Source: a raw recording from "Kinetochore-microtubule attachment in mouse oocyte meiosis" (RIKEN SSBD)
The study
The authors ask how the stability of kinetochore-microtubule attachments is regulated in space and time during meiosis I in mouse oocytes, including the roles of Aurora B/C kinase, bivalent stretching and kinetochore phosphorylation.

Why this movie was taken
It is one of a collection filming kinetochores and chromosomes in live oocytes in an experiment with the Aurora B/C inhibitor AZD1152. The archive says the drug was added 3 h after nuclear envelope breakdown, but the frame of addition is not recorded and the set may include untreated controls, so treatment during this recording is uncertain. It is one of two recordings in the session, probably consecutive parts. Left: confocal fluorescence, maximum projection of 17 planes 1.5 µm apart; green is mEGFP-CENP-C (kinetochores), magenta H2B-mCherry (chromosomes). Right: transmitted light, middle plane only. 41 frames, about 5.07 min apart, 0 to 202.6 min; stage at the start not recorded. Field 30 µm, 0.119 µm per pixel. Eighteen frames are missing (black). Whole-field jumps are probably microscope re-centring. Images are smoothed with fixed contrast; bleaching is uncorrected. The projection hides depth, and microtubules are not labelled.

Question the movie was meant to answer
How do the chromosomes and their kinetochores change in shape, position and arrangement over the recording?

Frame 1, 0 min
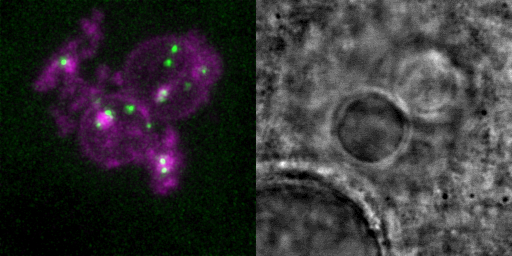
This mouse oocyte appears to be still in prophase I arrest, with its chromosomes not yet condensed and no kinetochore likely to be engaged with a spindle. Its nucleus, the germinal vesicle, should hold 20 bivalents, each a pair of homologous chromosomes joined by crossovers and sister cohesion. H2B-mCherry reports diffuse, thread-like chromatin that wraps two nucleoli as thin shells, matching two round bodies in transmitted light; the one in focus is about 8 µm across, and the other is blurred by depth. mEGFP-CENP-C, an inner-kinetochore protein, marks only about a dozen foci where 40 kinetochores are expected. Several sit on dense chromatin clumps, probably chromocentres, where centromeres from different chromosomes cluster, although projection overlap also lowers the count. The large rounded body beside the nucleus carries no chromatin and may be an oil droplet left by microinjection.

In normal meiosis I, the nuclear envelope breaks down, the chromosomes condense, and microtubules self-organise into a bipolar spindle. Sister kinetochores then act together, so homologues are pulled to opposite poles and the bivalent stretches. Aurora B/C phosphorylates kinetochores and destabilises attachments, and stretching is thought to relieve this. AZD1152 tests that control, but a drug added 3 h after breakdown could not yet be acting here.

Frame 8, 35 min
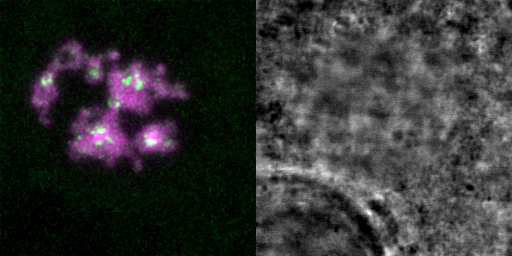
The oocyte has resumed meiosis: its nucleoli have dissolved and its chromatin is condensing, so nuclear envelope breakdown probably falls between 20 and 35 min. Both nucleoli were still sharp spheres at 20 min and are gone by 35 min, when the nuclear region looks evenly granular. The envelope is unlabelled; a faint outline around the nucleus at 15 min, probably the envelope, is no longer seen. CDK1–cyclin B activation normally drives these steps. H2B-mCherry, which outlined thin perinucleolar shells, now fills brighter, knobbly masses in an area shrunk from about 22 by 22 to 18 by 15 µm, so the chromatin probably collapsed inward as the nucleoli vanished. In other mouse oocytes with chromatin-ringed nucleoli, condensation where the nucleolus had been coincides with breakdown (PMC4016838).

CENP-C foci are smaller and more numerous, grouped within these masses, suggesting that clustered centromeres are starting to separate. Individual bivalents are not resolved, and nothing suggests bipolar stretching yet.

Breakdown at 20–35 min would put drug addition around 200–215 min, so most of this recording probably precedes it.

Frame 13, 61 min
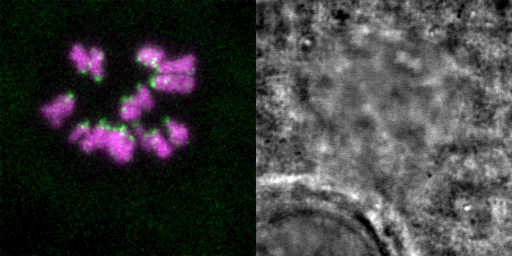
The oocyte appears to have entered early prometaphase: its chromosomes have condensed into separate compact bodies, with their kinetochores turned toward a shared centre. Chromatin was still knobbly and connected at 41 min, so most of this change fell in the unseen 20 minutes that followed. H2B-mCherry now marks smooth, sharp-edged rods and lobes, probably bivalents, although overlap still hides the full 20.

The large CENP-C clusters have resolved into small foci at chromosome ends, as expected for telocentric mouse chromosomes, so centromeres have largely dispersed from their chromocentres. Most foci face the interior while arms point outward around a chromatin-poor zone; the central mass may lie above or below it. In other mouse oocytes, a growing microtubule ball produces this arrangement by pushing arms outward, a probable cause here, though microtubules are unlabelled.

The V-shaped pair holds roughly 1.5 times the H2B-mCherry signal of the lone body next to it, so it is probably two neighbouring bivalents rather than one. Both lobes carry foci at their inward ends, not at opposite ends. That argues against bipolar stretching, so stable biorientation is unlikely yet.

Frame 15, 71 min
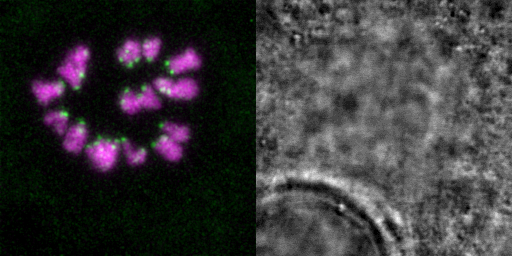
The oocyte is still in early prometaphase, and its chromosomes are spreading apart around the kinetochore-facing interior. The crowded chromatin along the lower side has loosened, with separate bodies now spaced around the left of the ring. The H2B-mCherry outline has widened modestly, from about 18 to 20 µm. Chromosomes are therefore moving along and slightly outward, as expected if they ride on the surface of an enlarging microtubule mass, though microtubules are not seen.

The 17 planes span roughly 24 µm, so an almost empty centre in the projection suggests a ring rather than an evenly covered sphere. One group still sits inside it, perhaps at another depth. About a dozen bodies are resolved; the brightest carries several CENP-C foci, so it probably contains stacked bivalents.

CENP-C foci still cap mainly the inward ends, and no bivalent shows foci drawn to opposite ends. Kinetochores probably have side-on or weak microtubule contacts, without biorienting tension.

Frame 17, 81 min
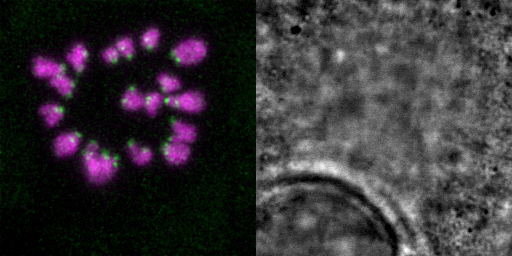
The oocyte remains in early prometaphase, and its chromosomes are spreading into a rounder, more open ring while staying tethered or oriented toward a shared interior. The H2B-mCherry outline has widened from about 15.5 to 18.5 µm across its short axis, but only from about 20 to 20.5 µm along its long axis. Growth of a central microtubule mass could push the chromosomes outward this way, but a tilted ring turning face-on would also widen mainly one axis.

Spreading has also separated neighbours: the upper body with several CENP-C foci now appears as two, the body that was V-shaped at 61 min has parted into two, and the inner group has divided. About 17 are resolved, nearer the expected 20 bivalents, so this is probably reduced overlap rather than homologues separating.

The kinetochores still lie mainly at inward ends, and a smaller V-shaped body keeps foci on both inward tips. This resembles the prometaphase belt, in which chromosomes gather at the rim of the future spindle equator in other mouse oocytes before they stretch (PMC12457643). No bivalent is clearly stretched yet, but a belt seen face-on would place the future spindle axis along the line of sight, where the projection hides stretch.

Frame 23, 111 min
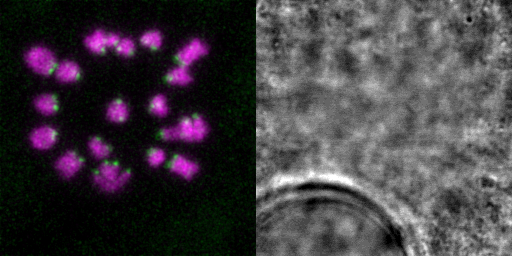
The oocyte remains in prometaphase, its chromosomes now spread out around a shared centre, with little sign of biorienting force. The H2B-mCherry outline widens only about 1 µm along each axis over 30 min, to roughly 22 by 19 µm, against 3 µm across the short axis in the previous 10 min. Expansion has therefore slowed; growth along both axes fits modest enlargement of a central microtubule mass better than a turning ring alone, though microtubules are unseen.

Most change came after 86 min: neighbours rearranged and the inner group dispersed, leaving about 18–20 resolved bodies, close to the expected 20 bivalents.

Peripheral bivalents still mostly turn CENP-C foci inward, arms outward, so their kinetochores probably keep side-on or unstable contacts. One central bivalent has foci near opposite ends but stays compact, so opposed orientation may be beginning without clear tension, or it is simply seen along the optical axis. A right-hand body extends a CENP-C-tipped projection inward, perhaps from local pulling, but overlap obscures it.

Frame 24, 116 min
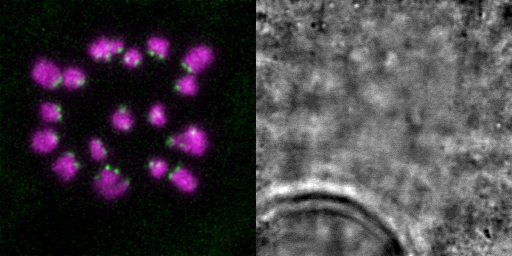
The bivalents keep their prometaphase ring, jostling rather than making progress toward biorientation. The H2B-mCherry outline stays at about 22 by 19 µm, so the outward spread has paused or become too slow to detect over 5 min. Most chromosomes shift together in the same direction as the nearby droplet, so that displacement is not chromosome motion. Beyond it, neighbours on the left side shift by only about 1 µm, consistent with weakly held chromosomes moving on a microtubule mass.

CENP-C foci still lie mostly at inward ends; one upper bivalent now shows two foci side by side facing the centre, as expected if its homologues have not been drawn apart. The central bivalent keeps opposed foci about 2 µm apart, so that geometry persists without added stretch. The right-hand projection still points inward, but its body shortens from roughly 5.5 to 4.5 µm, so it shows no growing pull; relaxation, tilting or overlap could explain this.

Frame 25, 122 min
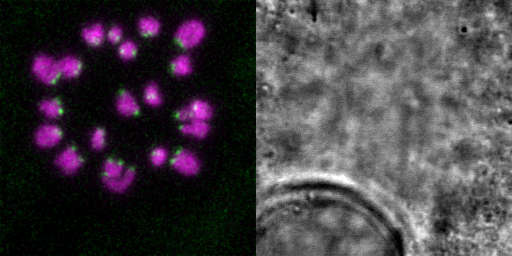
Most bivalents remain in the prometaphase ring without obvious biorienting tension, but the central bivalent now gives the best sign so far of opposed pulling. Its CENP-C foci move apart from about 2.1 to 3 µm and sit at opposite tips of a longer body. Microtubules may be starting to stretch the homologues apart, although a bivalent tilting into the projection plane would look the same; persistence would favour tension.

The ring also rearranges: relative to the droplet, upper chromosomes move outward and lower ones shift the other way, widening the short axis from about 19 to 21 µm while the long axis stays near 21–22 µm. Many also circulate slightly in one direction, suggesting that the shared, unseen microtubule mass is turning, reshaping or tilting.

The right-hand body separates into adjacent parts with two CENP-C-tipped inward projections, so the single projection described earlier probably reflected overlap. These tips, and the paired foci on the uppermost bivalent, still face inward.

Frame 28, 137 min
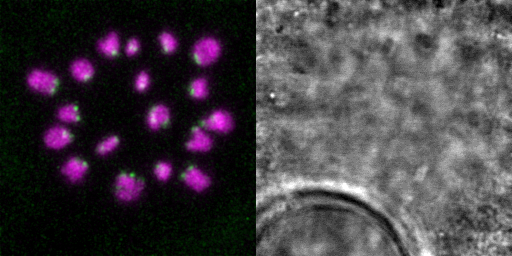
The bivalents are still in a prometaphase ring whose outline is now elongating, without clear biorienting tension. The H2B-mCherry outline lengthens from about 21.5 to 24 µm by 132 min, then holds, while its other axis stays near 20–21 µm. The outermost left and right bivalents move apart, so this is not droplet-shared drift. The microtubule mass may be starting to elongate, although a change in tilt or a few outward-moving chromosomes could also widen one axis.

The possible stretching of the central bivalent is not confirmed: its CENP-C foci are still opposed, about 2.6 µm apart, at 127 min, but a neighbour then overlaps it. Small inner bivalents are mobile: one moves inward from the upper ring, and another pivots by about 45° with hardly any lengthening, suggesting weak or changing contacts.

Peripheral kinetochores still face inward. About 18 bodies are resolved; allowing for the central pair and probable overlap in the lowest body, this fits 20 intact bivalents, with no sign of homologue separation.

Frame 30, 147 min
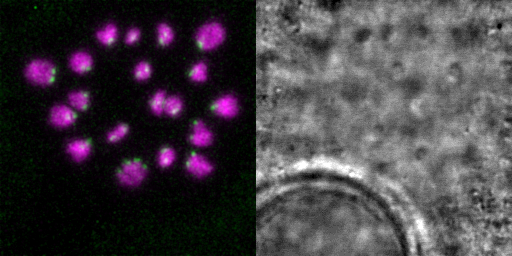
The bivalents remain in a prometaphase ring, still rearranging without clear biorienting stretch. The best-resolved case is the slender inner bivalent toward the lower left: its CENP-C foci stay near opposite ends in all three frames, about 1.5–1.9 µm apart. Its homologues thus hold opposed positions without detectable lengthening, as expected if attachments exert little net pull.

The central body divides into two adjacent H2B-mCherry bodies, each carrying CENP-C signal. These are probably the overlapping neighbours noted earlier, now sliding apart, rather than homologues separating, which normally occurs hours later. They bring the count to 19; the lowest body has about four inward-facing foci, enough for two bivalents, so 20 intact bivalents still fit.

Relative to the shared drift, the rightmost bivalent moves outward with its foci trailing inward, while a left-hand one moves inward by about 1 µm. The long axis reaches roughly 25 µm, a gain too dependent on individual bivalents to establish elongation of the unseen spindle.

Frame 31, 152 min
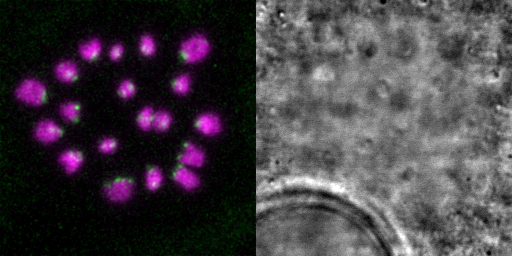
The bivalents remain in a prometaphase ring without sustained stretch. The slender inner bivalent gives the clearest evidence: its CENP-C foci draw closer from about 1.6 to 1.0 µm as its body shortens from roughly 3.1 to 2.4 µm and pivots. Its homologues have probably recoiled, or it has tilted toward the optical axis, which its slightly broader profile also allows; either way, its opposed kinetochores are not under clear, growing tension. The upper inner bivalent keeps opposed foci about 1.1 µm apart, and peripheral kinetochores still face mainly inward.

Nearly all the displacement is shared with the droplet. Beyond it, bivalents shift by under about 1 µm: two at the lower right come into contact, while the small one beside them moves outward. The long axis falls back from about 25 to 24 µm, so the recent gain was not sustained elongation. The two central bodies stay about 2 µm apart, further evidence that they are neighbouring bivalents rather than separating homologues. Nineteen bodies remain resolved.

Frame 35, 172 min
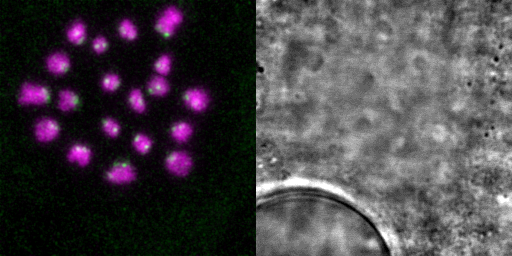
The bivalents remain in a prometaphase ring, turning and mixing without sustained stretch. Once the group's common shift is discounted, most circulate in the same direction by roughly 8°, suggesting that the unseen microtubule mass is turning with its chromosomes. The outermost left and right bivalents come about 2 µm closer together, the ring looks rounder, and the bivalents' mean distance from the centre falls from about 7.9 to 7.4 µm. That weakens the case for spindle elongation and may be the first gathering inward.

Inner bivalents move more individually. The small one near the lowest body slips inward by about 2.5 µm, mostly after 162 min, and now holds opposed CENP-C foci about 1.5 µm apart. The slender bivalent beside it re-lengthens to about 2.9 µm by 162 min, then pivots by about 30–50° without lengthening further. Its foci, about 1.4 µm apart, suggest fluctuating pull or tilt.

The central bodies separate to about 3 µm, one approaching a bivalent above it; each carries paired foci, supporting two intact bivalents. Nineteen bodies are resolved, and peripheral kinetochores still face mainly inward, so stable biorientation remains unlikely for most.

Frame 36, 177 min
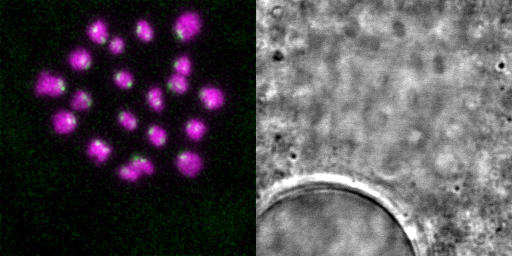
The bivalents remain in a prometaphase ring, but some inner ones now share an orientation, a possible first hint of a common spindle axis. Three inner bivalents hold CENP-C foci near opposite ends, along axes within about 10° of one another. The upper one's foci move from about 1.2 to 1.6 µm apart as it swings into line, while the other two change by 0.3 µm or less. Microtubules may be aligning their homologues towards opposite poles, but without clear stretch; tilt or chance could also explain it.

The lowest body divides into two H2B-mCherry lobes whose CENP-C foci still face inward. Given its earlier four foci, these are probably two overlapping bivalents, bringing the count to the expected 20, rather than separating homologues.

Most movement is shared drift. Beyond it, the ring turns by only 2–3° and its outline barely changes, at about 22 by 20 µm. Peripheral kinetochores still face mainly inward, so most bivalents probably lack stable biorientation.

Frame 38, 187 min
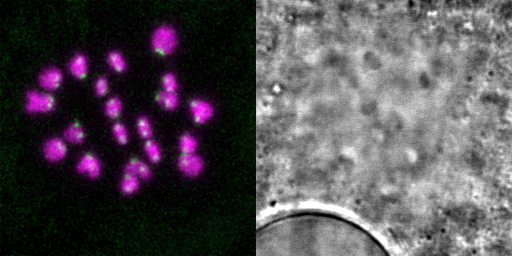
The oocyte appears to be acquiring a common spindle axis: more inner bivalents now point the same way, supporting the hint at 177 min, though without clear stretch. Four of them hold CENP-C foci near opposite ends along axes within roughly 10° of one another, and the small and upper bivalents above them lie close to that direction. The kinetochore axes of these four turn by about 20–40°, opposite to the ring's own turn of roughly 7°, so rigid rotation cannot explain this. Microtubules are probably organising into a more bipolar array that orients homologues towards opposite poles, although tilt could contribute. In these four, foci stay only about 1.2–1.8 µm apart, arguing against strong, stable tension.

A small upper bivalent moves inward by about 2 µm relative to the group and several neighbours by about 1 µm. Some inner ones now lie end to end along the shared axis rather than side by side, so this is not a metaphase plate. All 20 bodies remain intact, and many peripheral kinetochores still face inward, so orientation is advancing unevenly.

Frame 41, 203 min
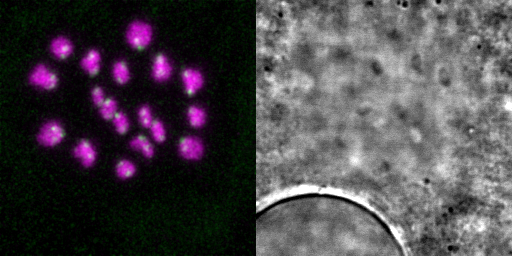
The oocyte ends the recording still in prometaphase, with its inner bivalents keeping the emerging common axis but showing no clear stretch. Five inner bivalents stay within roughly 20° of one another. Their CENP-C foci remain near opposite ends, about 1–2 µm apart, changing by 0.3 µm or less where they can be followed. In three of them, though, the foci have drawn apart by about 0.4–0.5 µm since 172 min, to 1.6–1.9 µm. Microtubules, unseen here, are probably orienting the homologues; the slow widening may be the first weak pull, or tilt into the projection plane.

Relative to the group's shared drift, several upper bivalents move inward by about 2–3 µm. Three inner ones now form a staggered, nearly end-to-end chain rather than a metaphase plate. A bivalent above them pivots by about 40°, out of line, so alignment is uneven. The H2B-mCherry outline shrinks along both axes, from about 22 by 20 to 21 by 18.5 µm, and the mean distance from the centre has fallen steadily from 7.9 µm at 152 min to 6.5 µm. That fits gradual gathering better than tilt alone, which would shorten mainly one axis.

Eighteen bodies are resolved because two neighbouring pairs now probably overlap; no homologues visibly separate. Many peripheral kinetochores still face inward. The recording ends around the earliest estimated time of drug addition, so it cannot establish an inhibitor effect.

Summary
In normal mouse meiosis I, microtubules self-organise into a bipolar spindle. They capture kinetochores, often weakly at first, and eventually pull the homologues of each bivalent towards opposite poles. Here the oocyte starts in prophase I arrest (0 min), with diffuse chromatin around two nucleoli and clustered centromeres. The nucleoli are gone and the chromatin has contracted by 35 min, so nuclear envelope breakdown probably falls between 20 and 35 min. By 61 min compact bivalents turn their CENP-C-marked ends inward and their arms outward. They spread into an open ring by 81–122 min, probably carried by a growing microtubule mass, which is unlabelled. The ring then turns and mixes, and from about 160 min it slowly gathers inward: the mean distance from its centre falls from 7.9 µm at 152 min to 6.5 µm at 203 min. Inner bivalents hold opposed kinetochores without strong stretch, and from 177 min several share an orientation, suggesting an emerging spindle axis. In control oocytes of another study, spindle elongation began about 2 h after breakdown (PMC12457643), which here would be about 140–155 min. At 203 min the oocyte is still in prometaphase: no metaphase plate has formed, no homologues visibly separate, and many peripheral kinetochores still face inward.

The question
The movie answers the descriptive question partly. Condensation and centromere dispersal show clearly at 0, 35 and 61 min, although missing frames hide their exact timing. The ring of inward-facing kinetochores is clear at 81–172 min, and partial alignment of inner bivalents at 177–203 min. CENP-C foci in the inner bivalents stay mostly 1–2 µm apart, widening by only 0.4–0.5 µm in three of them after 172 min. The central bivalent's increase to about 3 µm at 122 min was not sustained, so stable biorientation is unsupported. Stretch can be seen in this kind of recording: another oocyte of the same set, with breakdown at a similar time, has slender bivalents with foci about 3.5–4 µm apart at 172–203 min. This oocyte therefore either lags or has its stretch hidden, since a ring seen face-on may put part of the spindle axis along the line of sight. The movie does not show how Aurora B/C controls attachment: addition 3 h after breakdown would fall around 200–215 min, at or after the end, and treatment itself is uncertain.

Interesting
1. Inner bivalents are smaller than peripheral ones: about 4.5 against 6.5 µm² in projection at 147–203 min, and distance from the centre rises with size. Among those in the ring at 122 min, the smaller tended to move inward most by 187 min. Microtubule pushing on chromosome arms may hold large bivalents outward more strongly. In other oocytes, chromosomes that move to the inner spindle region stretch earlier (PMC12457643). Confidence is moderate for the pattern, because tilt and overlap alter apparent size, and low for the cause. Measuring 3D volume against radius, with chromosome identification by FISH and kinesin-10 (KID) depletion, would test it.

2. Most bivalents circulate together by about 8° between 152 and 172 min, while the kinetochore axes of four inner ones later turn against the ring (177–187 min). The microtubule mass may turn as a whole while its inner region reorganises into a common axis. I am fairly confident of the motion but not of its cause. Imaging labelled microtubules and poles in 3D, with or without kinesin-5 inhibition, would test it.

3. Three inner bivalents form a nearly end-to-end chain (203 min). They may share a microtubule bundle before congressing. Confidence is low, since they may lie at different depths. Confocal stacks with labelled microtubules, or laser-cutting the bundle, would test it.

